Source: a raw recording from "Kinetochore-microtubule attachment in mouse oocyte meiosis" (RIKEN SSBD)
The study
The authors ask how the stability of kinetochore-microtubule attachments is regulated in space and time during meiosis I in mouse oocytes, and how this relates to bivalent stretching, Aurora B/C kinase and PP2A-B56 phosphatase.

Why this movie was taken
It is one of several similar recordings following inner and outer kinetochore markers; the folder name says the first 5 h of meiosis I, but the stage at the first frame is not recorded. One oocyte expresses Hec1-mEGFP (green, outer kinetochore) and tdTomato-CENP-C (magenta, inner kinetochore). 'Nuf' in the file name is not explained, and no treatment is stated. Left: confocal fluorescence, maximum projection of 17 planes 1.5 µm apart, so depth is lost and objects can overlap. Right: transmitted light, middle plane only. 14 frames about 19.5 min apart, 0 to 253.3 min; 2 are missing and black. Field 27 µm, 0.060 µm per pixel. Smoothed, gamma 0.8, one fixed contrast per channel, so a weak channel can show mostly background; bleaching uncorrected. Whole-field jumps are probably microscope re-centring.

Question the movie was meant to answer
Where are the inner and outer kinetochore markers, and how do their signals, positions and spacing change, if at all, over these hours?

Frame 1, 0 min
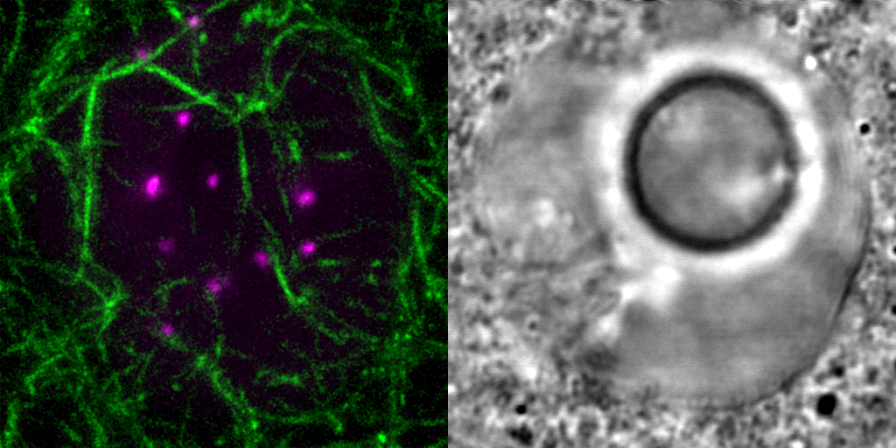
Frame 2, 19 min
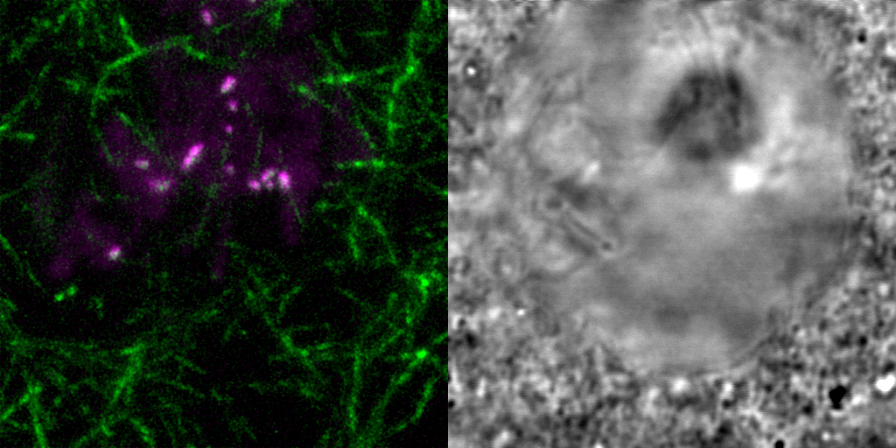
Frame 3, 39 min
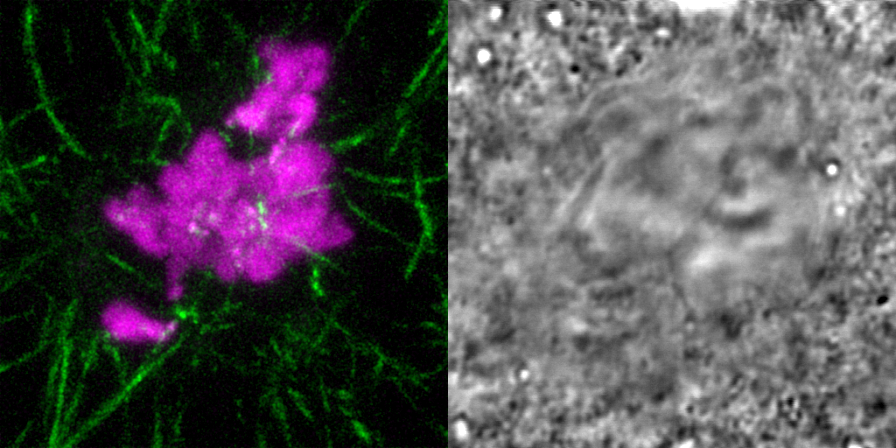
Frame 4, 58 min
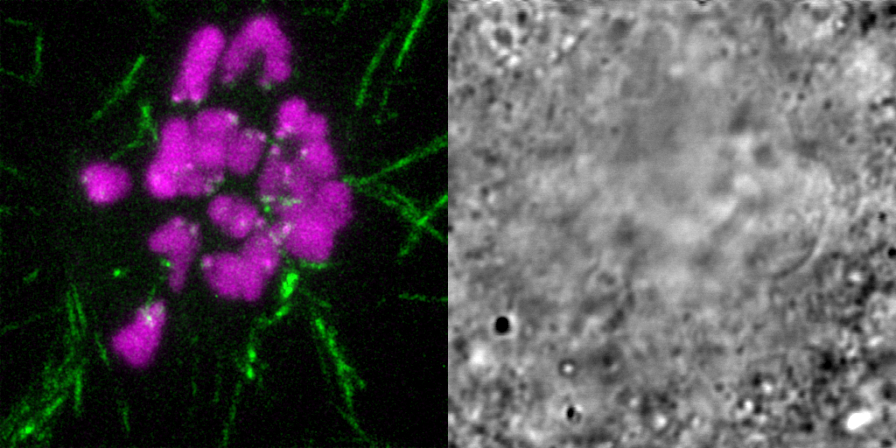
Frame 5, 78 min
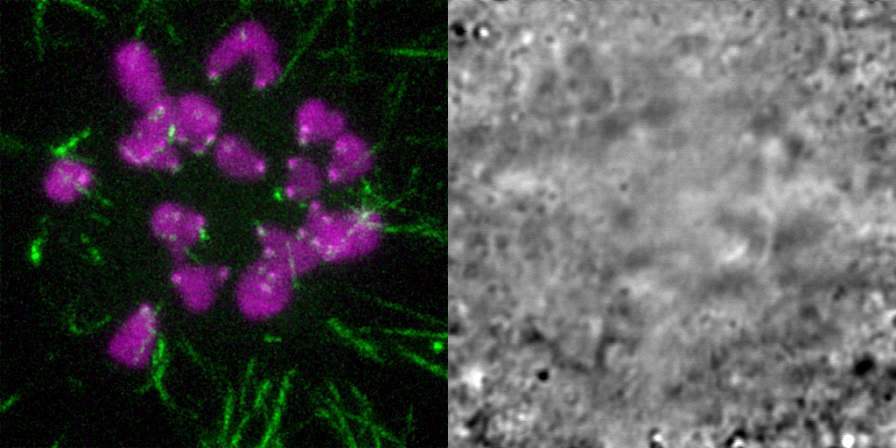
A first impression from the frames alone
Hec1 moves from bright cytoplasmic filaments to a faint spindle-shaped zone. Seen: bright Hec1-lined filaments surround the chromosomes until about 136 min, decline by 175–195 min and are scarce at 234–253 min, as a diffuse zone aligned with the transmitted-light streaks becomes evident. Kinetochore Hec1 changes little. Established: the Ndc80 complex binds microtubules directly. Inference: the filaments could be an unusually stable microtubule class, perhaps stabilised or bundled by expressed Hec1, that is dismantled as the spindle becomes bipolar. It is unexplained why the dense spindle is never labelled as brightly as these filaments; mitotic phosphorylation of Hec1 or differences in bundling could contribute.

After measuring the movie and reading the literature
Kinetochore protein coats cytoplasmic filaments that fade in meiosis
In four of four maturing mouse eggs examined, an artificially expressed fluorescent attachment protein coats long fibres in the cytoplasm, probably microtubules, and most of these vanish from view within four to five hours, while a dim glow in the division spindle appears early rather than replacing them.

What these fibres are, and why they go, cannot be tested here: there is no tubulin channel, drug, expression series or binding mutant. What can be counted is their loss from view, in 4 of 4 oocytes filmed from 0 to 4-5 h.

At the first frame of the main movie the nucleus is intact and Hec1-mEGFP lines long curved cytoplasmic fibres. Detected length falls from 352 to 24 µm over 253 min, with a small rise at 58-97 min. Density outside the chromosome zone falls about twelve-fold, so a larger spindle in the field is not the whole cause. Kinetochore Hec1 does not fall during the late loss in the two oocytes where it can be measured, which argues against bleaching; the control is missing in the other two. L18 starts weakly and peaks near 78 min; L9 still has filaments in its last frame.

'Moves' is not supported. The diffuse zone is present at 39 min while filaments are abundant and changes little afterwards; in L18 it even dims. It may be soluble protein in organelle-poor space. The first large loss coincides with nuclear breakdown (seen in the main movie), so a link to bipolarisation is not supported.

Late filaments exist: in 1 MII movie a bright straight one far from the spindle is recognisable for about 8 min. It was not followed from meiosis I. In the 5 h movie they lie along the spindle edge and may belong to it.

The projection matters. A maximum projection exaggerates thin bright objects over a diffuse spindle and superimposes filaments, so the contrast between fibre and spindle is qualitative only. It would not by itself create long continuous fibres, nor their loss with the same plane settings, but 24 µm of depth leaves displacement as a partial cause. Black clipping inflates zone contrast.

The ordinary explanation is best: an expressed microtubule-binding protein decorates the interphase array, which M-phase entry removes or uncoats. Ndc80 binding and its phosphoregulation are known. The nearest paper opened, PMC5778756, shows staged interphase microtubule loss in human cells and persistent extraspindle bundles under a stabilising MAP mutant. In mouse oocytes Hec1 is mainly extranuclear before breakdown. New here is only the oocyte Hec1 case. Bundling by expressed Hec1 stays speculative: survivors brighten in 2 of 4, transiently, and not in the main movie. 'Nuf' may mean Nuf2 co-expression; that is a guess.

The source paper could not be read. The practical value is a caution that Hec1 reporters also label filaments outside the spindle.

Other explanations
1. Bleaching or display scaling: against in main and L13 (kinetochore and zone signals hold). In L18 the zone falls by about a third, so bleaching may contribute there, but filaments go to zero. Whole explanation 0.05.
2. Filaments displaced outside the 27 µm field and 24 µm stack by the growing spindle or re-centring: area normalisation still gives about 12-fold loss in the main movie, but the stack samples part of an oocyte and the MII filaments are far from the spindle. Partial contribution 0.4; whole explanation 0.15.
3. Microtubules persist but Hec1 dissociates (for example by phosphorylation): not excluded without tubulin. Brightening of survivors argues against it in 2 of 4 oocytes only. 0.3 as main cause.
4. Non-microtubule Hec1 polymers or aggregates: not excluded, especially the rigid MII rods. 0.1-0.15.
5. Diffuse zone is soluble Hec1-GFP in organelle-poor spindle space: for, smooth, early, coincident with smooth transmitted-light texture; against, inside/outside ratio 2.0-3.6 (inflated by black clipping) and faint spindle-parallel streaks in the 5 h and MII movies. 0.5, undecided.

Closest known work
Nearest opened: PMC5778756 (passages). HeLa interphase microtubules are dismantled in two steps at mitotic entry; a non-phosphorylatable ensconsin/MAP7 fragment stabilises clumps that persist outside the spindle until the end of division. Same: staged loss, persistent extraspindle bundles under an expressed microtubule binder. Different: human mitosis, another protein, minutes not hours, with a tubulin marker.
PMC3659288 (passages): in GV mouse oocytes most Hec1 lies outside the nucleus with cyclin B2 and becomes kinetochore foci after nuclear breakdown. Passages report no filaments.
PMC7054225 (passages): Ndc80-microtubule binding, clustering, phosphoregulation; no oocyte filaments.
PMC3030568 (passages): N-terminal EGFP-Hec1 alters attachments in human cells; here the tag appears C-terminal from the name.
PMC7253481, PMC12214816 (passages): Ndc80/Nuf2 in oocytes, same group; cytoplasmic filaments not described in the passages seen.
PMC12056248 (passages): HEC1-GFP in mouse oocytes; not mentioned in passages, figures not seen.
PMC4501430 (passages): microtubules on the oocyte nuclear envelope; no Hec1.
Left as new: only the description of Hec1-mEGFP filaments in mouse oocyte cytoplasm, their loss over hours in 4 of 4, and late examples in 1 MII movie.

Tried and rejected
Bleaching, saturation and spindle-crowding tests did not remove the decline in the main movie. Kinetochore Hec1 before about 100 min, and throughout L18 and most of L9, could not be measured because CENP-C covers the chromosomes (74-266 'spots' found). Automatic diffuse-zone segmentation is unreliable in main frames 1-2 (it picks filament haze). A filament-to-spindle mass balance was rejected: maximum projection and black clipping forbid it. The pooled MII ridge intensities (122-228) cannot be given as filament values: most of those frames show few or no filaments in the field and the detector also takes kinetochore clusters; only frames 17-22 (95th percentile 181-228) have conspicuous bright filaments. Likewise the 10-45 µm 'filament' in the 5 h movie may include spindle streaks. Detector false positives were not estimated on a filament-free control, as none exists. Linking loss to bipolarisation was rejected. L26 could not be opened. Ten literature searches found no report of Hec1 filaments in oocyte cytoplasm.

